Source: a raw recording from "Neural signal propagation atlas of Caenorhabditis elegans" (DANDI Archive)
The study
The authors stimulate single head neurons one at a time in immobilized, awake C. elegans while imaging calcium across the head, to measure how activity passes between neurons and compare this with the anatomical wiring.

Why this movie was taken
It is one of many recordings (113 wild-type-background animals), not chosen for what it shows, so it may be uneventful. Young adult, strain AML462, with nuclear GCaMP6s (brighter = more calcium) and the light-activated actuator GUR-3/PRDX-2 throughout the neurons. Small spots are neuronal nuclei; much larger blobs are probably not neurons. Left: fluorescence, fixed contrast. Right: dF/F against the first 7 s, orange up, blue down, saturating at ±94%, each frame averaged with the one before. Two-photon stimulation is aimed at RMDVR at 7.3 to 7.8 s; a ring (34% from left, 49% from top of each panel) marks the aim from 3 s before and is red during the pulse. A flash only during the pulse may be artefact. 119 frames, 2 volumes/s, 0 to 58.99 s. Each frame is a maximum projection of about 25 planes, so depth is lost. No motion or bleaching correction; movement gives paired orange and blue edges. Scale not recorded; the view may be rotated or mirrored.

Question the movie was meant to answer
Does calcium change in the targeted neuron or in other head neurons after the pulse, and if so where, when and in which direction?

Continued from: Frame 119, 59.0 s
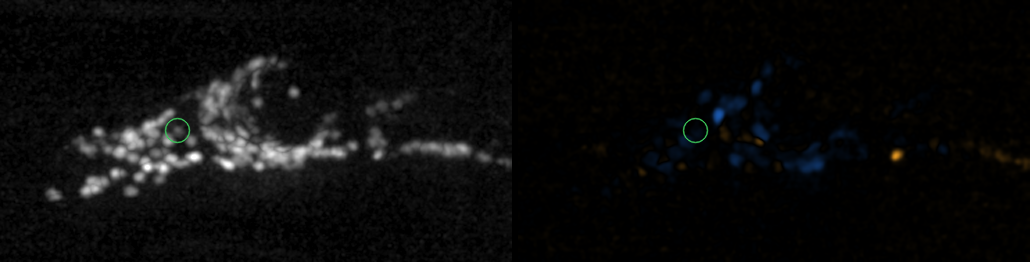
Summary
Head neurons of this worm exchange signals through synapses and gap junctions, mostly in the nerve ring, and nuclear GCaMP6s reports each cell's calcium with a lag. Light on RMDVR at 7.3 to 7.8 s should depolarise it through PRDX-2/GUR-3. A one-volume flash at 7.5 s was probably stimulation light. A neuron flanking RMDVR brightened by about 40% from the pulse until about 12 s. A nucleus just behind RMDVR then rose from 9.5 s, and a ganglion pair and a neuron near the front of the ventral cord from 10 to 10.5 s. RMDVR rose from 11 to 11.5 s, peaked near three times baseline at 16 to 20 s and was back at baseline by 35.5 s. Rear cord nuclei rose from 14 s and peaked near 24 s at about three times baseline, and a neuron beside RMDVR was active from 30 s to about 47 s. Several ganglion nuclei lost half or more of their signal. By 59 s one neuron near the front of the cord remained strongly high. The cells probably entered a shared network state, each with its own duration.

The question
The movie answers this partly. Calcium rises after the pulse in RMDVR, strongly but 3 to 4 s late, and in several ganglion and ventral cord neurons from 2 to 3 s. It falls in at least three ganglion nuclei: an elongated one and another from about 11 to 13 s, to about half, and one at the front of the ganglia from about 25 s, to about a fifth by 59 s. Across the head the signal fell by only about 10% and sideways movement was negligible, so bleaching does not explain these; inhibition or withdrawn excitation probably does. The movie does not show that the pulse caused the changes: this is one trial with a short baseline. RMDVR's delay does not rule it out, because most targets that responded in other animals of this dataset also began 1.5 to 3 s after their pulse.

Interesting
First, RMDVR rose 1 to 2 s after other neurons and stayed up for about 20 s. Slow direct actuation, network drive or both could explain this, perhaps prolonged by the plateaus known in RMD cells (PMC6602206). I am fairly sure of the order in nuclear calcium, less that it is the order of depolarisation. Repeated pulses and sham trials, with RMDVR voltage recording, would test it.

Second, of two touching neurons near the front of the ventral cord, one faded from about 32 s to baseline by 50 s, while the other dipped and then rose again to about 2.7 times baseline. It may hold a plateau or receive renewed input. I am fairly sure of the divergence, unsure of the identities. NeuroPAL identification, then silencing its inputs during the bout, would separate these.

Third, activity fell in some ganglion neurons as others rose, and the neuron beside RMDVR switched on as RMDVR waned. This could reflect opposed groups in one motor state, including alternation between head motor neurons, or separate spontaneous bouts. I am fairly sure of the events, unsure of the links. Longer, motion-corrected unstimulated recordings of identified cells would show whether the pattern recurs.

